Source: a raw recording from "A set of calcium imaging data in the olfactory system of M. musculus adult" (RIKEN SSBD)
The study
Two-photon GCaMP imaging in living adult mice of sensory neuron cell bodies, their axon terminals in olfactory bulb glomeruli, and mitral/tufted cells, comparing activity during nasal airflow and during odors at several dilutions.

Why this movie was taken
It is one of many recordings in the odor series. The mouse is tracheotomized, with artificial sniffing, one cycle per 0.6 s (inferred). The target is olfactory bulb mitral/tufted cells, inferred to be dendrites in glomeruli, with GCaMP3 (brighter when calcium rises). The odor is butyric acid 1:100 (inferred from the file label) for 12 s; onset was not recorded and is inferred at about 55 s. Both panels show the same 489 x 24 µm strip, 0.66 µm per pixel. Top: fluorescence, fixed contrast, lightly smoothed. Bottom: dF/F against the mean of 48-53 s, blurred by 4 µm: black no change, red +30%, yellow +80%, white +150% or more, blue -25%, cyan -50%. 255 frames, 0.110 s apart, each the mean of 3 scans, cover 48.0 to 75.9 s of an 81 s recording. Motion and bleaching are uncorrected, and detector offset is not subtracted.

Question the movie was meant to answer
Does mitral/tufted cell fluorescence change around the odor exposure or with the sniff cycle and, if so, where, when and in which direction?

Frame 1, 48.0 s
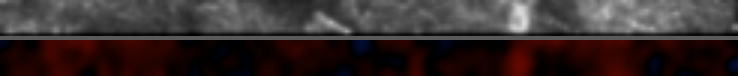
Mitral and tufted cells, the output neurons of the olfactory bulb, are probably being seen here where their apical dendrites branch into tufts inside glomeruli. From other work, each glomerulus gathers axons of sensory neurons sharing one odorant receptor. Those axons release glutamate onto the tufts, while periglomerular and short-axon cells restrain or reshape the drive. Depolarization and spikes open calcium channels, and GCaMP3 reports the calcium with a lag of a few tenths of a second. Nasal airflow alone can drive this circuit, because many sensory neurons are also mechanosensitive, so sniffing may impose a rhythm before any odor arrives. Butyric acid will then test which glomeruli are excited, suppressed or left locked to airflow.

For now the network is at rest under presumably odor-free airflow. Mottled neuropil patches, probably several glomeruli, are separated by dimmer gaps; an oblique bright process may be a dendrite, and a compact bright profile may be a soma or thick dendrite, though resting brightness reflects GCaMP3 amount as well as calcium. Several patches and the compact profile sit slightly above their baseline mean, clearly below +30%. That fits a high point of sniff-coupled calcium, but one frame cannot exclude noise, motion or early bleaching.

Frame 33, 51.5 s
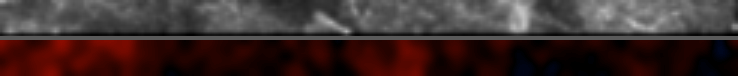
Mitral and tufted cells are already following the sniff cycle before any odor arrives. Their calcium rises and falls together along the whole strip, with peaks near 48.5, 49.1, 49.7, 50.3, 50.9 and 51.5 s and lows between them, one cycle per 0.6 s. The high point at 48.0 s was therefore probably one of these sniff peaks. In anesthetized rats, clean air drawn through the nose is enough to pattern mitral/tufted firing, attributed to mechanosensitive sensory neurons (PMC3027679), and the same drive probably acts here.

The swing differs by place: about 11% from low to peak in the tuft neuropil beyond the compact profile, 10% in that profile, 8% at the opposite end, but only about 3-4% just beyond the oblique process. Single peaks also vary; the opposite end is weak at 50.3 s and strong at 51.5 s. Glomeruli probably differ in airflow sensitivity. The oblique process itself barely pulses and nothing shifts sideways with the rhythm, so movement is an unlikely cause, though axial motion is not fully excluded.

The compact profile also drifts slowly, from about +6% to slightly below its mean when averaged over sniffs, perhaps recovering from earlier firing.

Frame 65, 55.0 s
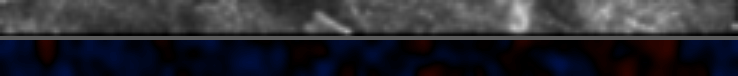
Mitral and tufted cells keep up the same sniff-locked calcium rhythm, with no odor response visible by the inferred onset. Peaks recur about every 0.6 s, near 52.1, 52.7, 53.3, 53.9 and 54.5 s, and the regions rise and fall largely together, with the same size differences as before. Peak size still changes from sniff to sniff: the tuft neuropil between the oblique process and compact profile is strongest at 52.7 s, about +8%, while the opposite end stays low on that sniff. Uneven sensory drive from one inhalation to the next could do this, and noise adds to it.

The shallow strip-wide dip just before 55.0 s is the low point between two sniffs, about -5 to -10% in most tufts at 54.8-54.9 s, and signal is already climbing out of it by 55.0 s. It is therefore no evidence of inhibition. If odor has only just been switched on, its delivery, receptor transduction and GCaMP3's rise may not have had time to show.

The compact profile dips most near 53.0 s but is back near its mean by 54.5-55.0 s, making steady bleaching a poor explanation for its earlier fade.

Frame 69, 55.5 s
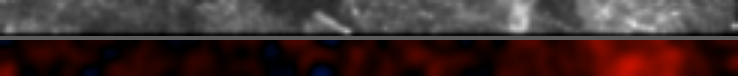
Mitral and tufted cell tufts beyond the compact profile have probably just received their first strong burst of odor-driven input. Their calcium was at the usual between-sniff low at 55.4 s, then jumped within one 0.11 s frame to about +15% on average and +20% at its core, above any pre-odor sniff peak. The rise covers about 70 µm, consistent with one glomerulus. Its fine bright strands brighten in place, arguing against sideways tissue movement, though a focus shift remains possible.

The jump starts when the next sniff-driven rise was due. This timing suggests that an inhalation delivered butyric acid to many sensory neurons sharing a receptor, whose near-synchronous glutamate release made the tufts depolarize and spike together. An unusually strong airflow-driven burst is an alternative, as onset was not recorded.

The other tufts rise only to about +2-7%, no more than the rising phase of an ordinary sniff. These tufts already tended to lead the sniff rhythm slightly before the odor, so part of their early start may be this usual phase lead. One elevated frame cannot yet show whether the response lasts.

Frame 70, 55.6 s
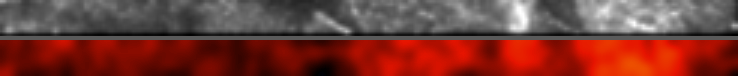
The odor-driven burst has probably now recruited mitral and tufted cells across several glomeruli. Within 0.11 s, the first tufts to respond, beyond the compact profile, climb further to about +35% on average and +40% at their core. The compact profile jumps from about +7% to +30%, and the tufts between it and the oblique process reach about +20-25%. Neuropil at the opposite end rises less, to about +10-20%. All of these exceed the pre-odor sniff peaks in the same places, which makes ordinary airflow drive alone a poor explanation.

This staggered recruitment fits glomeruli receiving the same inhalation with different receptor sensitivities and latencies; 1:100 butyric acid is probably strong enough to drive many receptor types. Excitation shared through local circuits may add to it, and out-of-focus neuropil may blur the boundaries. The area around the oblique process stays near baseline, so brightening is not uniform, although a focus shift could contribute.

The weak rise elsewhere at 55.5 s now looks like the start of this wider response. An unusually strong airflow-driven burst remains possible until persistence is seen.

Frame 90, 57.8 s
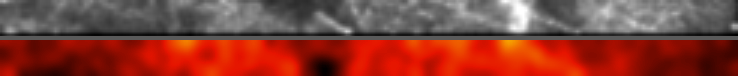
Mitral and tufted cells hold a widespread excitatory response for over 2 s, making a single airflow-driven burst unlikely. It rides on the sniff rhythm: peaks near 55.8, 56.3, 56.9 and 57.6 s fall where the pre-odor cadence of one per 0.6 s predicts, so each inhalation probably renews glutamate release on top of a raised plateau. A spot beside the oblique process stays within a few percent of baseline, which argues against a uniform brightness artifact.

Glomeruli reach their maximum on different sniffs. The first-responding tufts peak at 56.2 s, near +60%, and already weaken on the next sniffs. The compact profile peaks at 56.3-56.9 s, near +70% and locally +80%; the dim gap beside it, crossed by a thin neurite, brightens too, so calcium may rise in a connected dendrite. The tufts just beyond the oblique process still grow until 57.6 s, near +50%, with a patch locally near +75%.

The low at 57.8-57.9 s, when the first responders fall to about +20% and the opposite end also fades, is the trough after the 57.6 s sniff, superimposed on a real decline. Receptor adaptation or periglomerular inhibition could reduce input sooner in some glomeruli.

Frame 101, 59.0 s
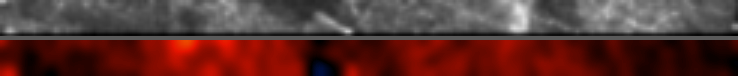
Mitral and tufted cells are losing much of their calcium response although the odor is probably still on, and the decline comes in steps set by the sniff rhythm. The first-responding tufts recover to about +25% at 58.0-58.1 s, so their low at 57.8 s was partly a trough. Signal over most of the strip is high at 58.1 s, lower at 58.4 s, partly restored at 58.7-58.8 s and low at 59.0 s. This continues the 0.6 s cadence present before the odor, suggesting inhalation-driven glutamate release that weakens with receptor adaptation, presynaptic inhibition or synaptic depression. Because the mouse breathes through a tracheal tube, chest movement need not follow this artificial rhythm, and no matching sideways shift is seen.

The decline is uneven. The compact profile falls from about +40% to +15%, and the first-responding tufts to about +5-10%, while a patch on the far side of the oblique process keeps about +30%, probably with longer-lasting input.

The spot beside that process slips roughly 5% below baseline. Local inhibition is possible, but slight movement of this dim area beside a bright neurite is equally plausible.

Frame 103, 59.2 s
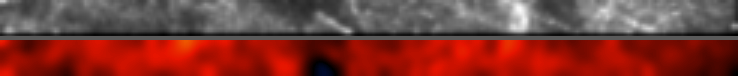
Mitral and tufted cells have probably received another inhalation-driven burst of input, so the low at 59.0 s was partly a trough between sniffs, and I overstated the loss of response. Calcium across most of the strip climbs from about +5-15% to +20-25% in two frames. The rise comes one sniff after the previous rebound, again on the cadence set before the odor.

Recruitment is slightly staggered, as at odor onset. The first-responding tufts, beyond the compact profile, have already risen to about +15% by 59.1 s, while tufts at the opposite end gain most of their signal in the next frame. Different sensory input latencies between glomeruli could explain this; in other mice, inhalation-linked glutamate signals onto mitral/tufted tufts also differ in onset between glomeruli, by tens of milliseconds or more (PMC8059884). The compact profile recovers to about +25%.

The brightest patch on the far side of the oblique process stays near +35%, so its input or calcium clearance is probably slower. The spot beside that process remains slightly below baseline, making a uniform brightness change unlikely, without settling whether it is inhibited or displaced.

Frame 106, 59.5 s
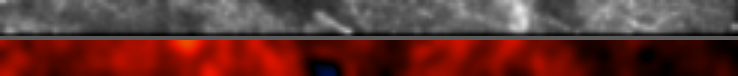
Mitral and tufted cells are now in the falling phase of this sniff, and the tufts that rose first also fall first. Calcium in the tufts beyond the compact profile drops from about +15-20% at 59.2 s to about +10% by 59.4 s and near +5% at 59.5 s, with parts at baseline. The opposite end instead stays high, near +25%, through 59.4 s before slipping to about +15%. Such staggered swings are hard to explain by one shared focus shift, so they favor glomeruli with different input timing within the sniff cycle, although uneven tissue tilt remains possible. The same lead, averaging about 35 ms, was already present in the airflow rhythm before the odor, so it is probably a standing property of these glomeruli; this cycle shows it unusually clearly.

Between inhalations, glutamate release probably wanes and pumps clear calcium. The early tufts fall nearly to baseline, probably because their drive is briefer or is cut off sooner by periglomerular inhibition. The compact profile declines to about +15%, and the most persistent patch stays near +30%, consistent with prolonged input. The spot beside the oblique process is about 5% below baseline, its cause still unresolved.

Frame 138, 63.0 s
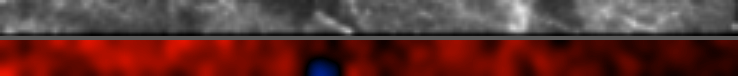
Mitral and tufted cells still answer every sniff about 8 s after the inferred odor onset, on a plateau that slowly falls. Peaks come about 0.6 s apart, near 60.0, 60.5, 61.1, 61.7, 62.3 and 62.9 s, with swings of about 9-13% from low to peak. Averaged over sniffs, the tufts on the far side of the oblique process sink from about +20-25% to +13-15%, and the formerly brightest patch from about +30% to +20%; the first-responding tufts hold only about +5-8%. Input to the far tufts is probably sustained but adapting.

The first-responding tufts dip about 5% below baseline at 61.3-61.4 s and rebound to about +15% by 61.7 s. The far tufts fall and rise with them from a higher plateau, so this is the between-sniff low of a small response rather than a separate bout of inhibition. The compact profile also touches or dips below baseline at sniff lows from 60.7 to 61.5 s, when its average briefly sags.

The spot beside the oblique process settles near 10% below baseline and follows the sniffs only weakly. The process itself has moved by roughly 1 µm, so displacement of this dim edge is the simplest explanation.

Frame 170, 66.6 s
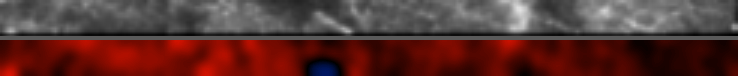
Mitral and tufted cells hold a weak response about 11 s after the inferred odor onset, still rising once per sniff and increasingly confined to particular glomeruli. Swings remain about 9-11% from low to peak in the main tufts, as large as or larger than before the odor, while the plateau beneath them keeps sinking. Averaged over sniffs, tufts on the far side of the oblique process go from about +13-15% to +10-14%, with a persistent patch near +15-20%, so their sensory input probably adapts only partly. Tufts between that process and the compact profile slip from about +11% to +7%.

The first-responding tufts stay weakest, from about +6% to +2% on average. Because their plateau is so low, each between-sniff low takes them to or just below baseline, as at 63.8, 65.6 and 66.2 s, and each inhalation lifts them again to about +7-15%. These recurring dips are the rhythm itself and need no separate episodes of inhibition.

The spot beside the oblique process stays about 10% below baseline while the process remains displaced by roughly 1 µm, which favors movement over local inhibition there.

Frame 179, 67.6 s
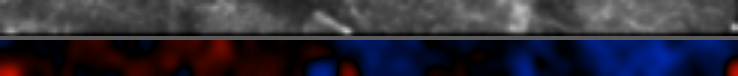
Mitral and tufted cells probably receive one more inhalation-driven burst, then lose most of their remaining calcium response near the expected end of the odor, about 67 s. Signal falls across the strip by 66.8-66.9 s, rebounds by 67.1 s and stays high at 67.2 s, then declines to a deeper low at 67.6 s. Peaks and troughs lie roughly one sniff apart, continuing the inhalation rhythm that has run throughout.

The first-responding tufts regain their usual late peak of about +7% at 67.1 s, then reach about 10% below baseline at 67.6 s, lower than at any earlier sniff trough during the odor. The compact profile and tufts toward the oblique process also slip below baseline, while the far tufts stay slightly above it with patches near +10%. Fading sensory input could produce this graded loss, with lingering periglomerular inhibition as a possible addition; tilt could exaggerate it. One deep trough cannot yet separate odor offset from another between-sniff low.

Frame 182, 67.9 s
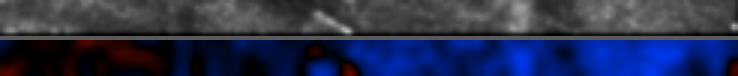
Mitral and tufted cells are probably leaving the odor response and dropping below their pre-odor calcium level. The 67.6 s low was not the bottom: signal sinks step by step through 67.9 s, when the sniff rhythm predicted a rebound at about 67.7-67.8 s. Only the tufts at the far end show a trace of it, hovering near +5%. That missing rebound elsewhere favors odor offset over another between-sniff trough, although the offset time is only inferred.

The first-responding tufts and the compact profile reach roughly 20% below baseline, and the tufts between that profile and the oblique process about 10-15% below. The far tufts nearest the process slip to slightly below baseline, leaving weak positive patches only toward the far end.

Loss of odor-driven glutamate release would let pumps lower calcium, and a fall below the airflow-driven resting level implies that this resting drive is reduced too. Adapted sensory neurons, lingering periglomerular inhibition or potassium currents after prolonged firing could each do that. Because everything falls together, a focus shift may deepen the drop, but its graded size preserves the earlier differences between glomeruli, and it is too abrupt for bleaching.

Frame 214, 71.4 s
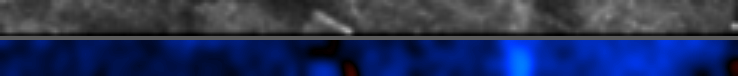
Mitral and tufted cells are now in a post-odor undershoot that lasts for seconds, so the fall at 67.9 s was not just a trough between sniffs. The far tufts, the last to hold a response, are below baseline by 68.0 s and average about -10% from 69 s on, easing only slightly by 71.4 s. The first-responding tufts ease from about -22% to -19%. The compact profile falls to about -30% by 69.1 s, locally -35%, and stays there.

The sniff rhythm continues but is weaker, and its loss is uneven. The far end still swings about 6% per sniff, against 8% before the odor, whereas the first-responding tufts keep only about 2% of their former 11%, and the compact profile about 3% of 10%. The cells that undershoot most have thus also lost most of their airflow response, which a simple focus change would not predict. Reduced sensory input is a good candidate: in other mice, suppressed mitral/tufted calcium was nearly always accompanied by reduced glutamate release onto the tufts (PMC8059884). Inhibition or afterhyperpolarization remains possible.

The oblique process has a persistently positive tip beside the negative spot and has moved by roughly 1 µm, which favors displacement over inhibition there.

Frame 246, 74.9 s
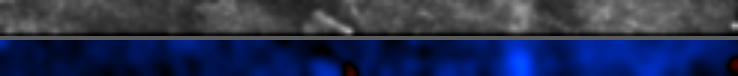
Mitral and tufted cells stay in the post-odor undershoot, now about 8 s after the inferred odor offset, with only slow, incomplete recovery. Averaged over sniffs, the compact profile eases from about -29% to -24% and the first-responding tufts from about -19% to -15%. The far tufts show little net change, about -8 to -10%. No new burst of excitation appears.

A small sniff rhythm persists: the far tufts swing by about 6% each 0.6 s, near the pre-odor 8%, and the tufts between the oblique process and compact profile by 5-6%. The first-responding tufts swing by only 3-4%, about a third of their pre-odor size. Airflow therefore still reaches the nose and drives part of the network, while the early responders remain insensitive. Adapted sensory input there is plausible, with waning inhibition or afterhyperpolarization as alternatives.

The undershoot remains deepest in the tufts whose response began first and faded soonest. These are also the brightest tufts, and the unsubtracted detector offset shrinks changes in dim areas, so brightness may account for part of the graded depth. The paired positive and negative spots at the oblique process persist, which supports a small lasting displacement.

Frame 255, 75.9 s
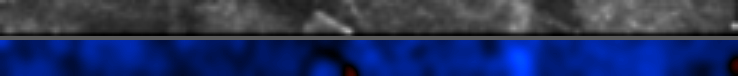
Mitral and tufted cells remain in the post-odor undershoot as the movie ends, about 9 s after the inferred odor offset, with little further recovery, while still pulsing weakly with the sniff. The whole strip sinks slightly at 75.2 s, eases by 75.5-75.6 s and sinks again by 75.8-75.9 s, by only a few percent. The spacing and timing continue the 0.6 s cadence that has run since before the odor, so these two shallow dips are probably between-sniff lows of surviving airflow-driven input. Too few cycles fall here to judge whether the early responders still lead.

The compact profile stays lowest, near -25%, and the first-responding tufts hover around -11 to -18%, while the far tufts lie near -6 to -12%. This graded order outlasts the odor, so resting drive or spiking is probably still held down most in the early responders, though a lasting focus change could contribute. The positive and negative pair at the oblique process is unchanged, again pointing to displacement rather than local inhibition.

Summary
Mitral and tufted cells collect glutamate from sensory axons in glomeruli, local interneurons restrain that drive, and GCaMP3 reports the resulting calcium with a lag. From 48.0 to 55.4 s the putative tufts already pulsed together once per 0.6 s sniff, by about 3-11% depending on place. At 55.5-55.6 s, on a sniff's rising phase, calcium rose abruptly, first beyond the compact profile and then across most of the strip. The early tufts peaked at 56.2 s (about +60%), the compact profile at 56.3-56.9 s (about +70%, locally +80%), and the tufts just beyond the oblique process only at 57.6 s (about +50%). The response declined unevenly while every sniff kept adding a pulse: by 66 s the early tufts averaged about +2%, the far tufts about +10-15%. Near the expected odor end, calcium fell below baseline within about half a second, in the far tufts last (by 68.0 s). The undershoot recovered only partly by 75.9 s, with a weakened rhythm. Reduced sensory input, inhibition or afterhyperpolarization could cause it.

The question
Mostly answered. Fluorescence changes around the inferred odor exposure: it rises across most of the strip at 55.5-55.6 s, persists unevenly for about 12 s, and falls below baseline from about 67.4 s in the early tufts and by 68.0 s in the far ones. It also changes with the sniff cycle, before, during and after the response. The rhythm has a period of 0.600 s, keeps its phase from start to end, and swings by about 11% before odor in the early tufts, 8% at the far end and 3-4% just beyond the oblique process; during the odor it is as large or larger, and afterward it shrinks to about 2-4% in the early tufts and 6% at the far end. Three repeat recordings with the same label show the same period, rise, and deeper undershoot in the early tufts and compact profile. No sideways movement accompanies the rhythm, and the oblique process barely pulses, so neural drive is likely; axial movement is not fully excluded. Fluorescence is back up at the start of the repeats, so permanent bleaching does not explain the undershoot. Without a recorded sniff signal, odor onset or blank trial, the labels "sniff" and "odor" remain inferred.

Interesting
1. The tufts that respond first also fade first, whereas the tufts just beyond the oblique process peak over a second later and last longest; the repeats agree. Glomeruli may differ in receptor affinity, adaptation or presynaptic inhibition. The pattern is clear, its cause unknown. Dilution series with sensory-terminal imaging and GABA-B receptor block would test it.

2. The early tufts lead the far end by about 35 ms within the sniff, both before and during the odor, so glomeruli may have standing phase preferences. Confidence is moderate: the pre-odor lead recurs in the repeats at about 25-35 ms, but it is a fraction of a frame, and the lead during odor is not seen in one of them. Sniff-triggered averages with recorded airflow and shifted sniff rates would test it.

3. The undershoot is deepest in the compact profile (about -30%) and the early tufts (about -20%), where the airflow rhythm is also cut most in absolute size. Prolonged odor may leave their sensory neurons adapted, so that airflow drives them less; in other mice, suppressed mitral/tufted calcium usually went with reduced glutamate input (PMC8059884). Confidence is moderate for the pattern, because these are also the brightest regions and detector offset was not subtracted, and low for the mechanism. Imaging sensory terminals or glutamate after the odor, with and without nasal airflow, would separate lost input from inhibition and afterhyperpolarization.

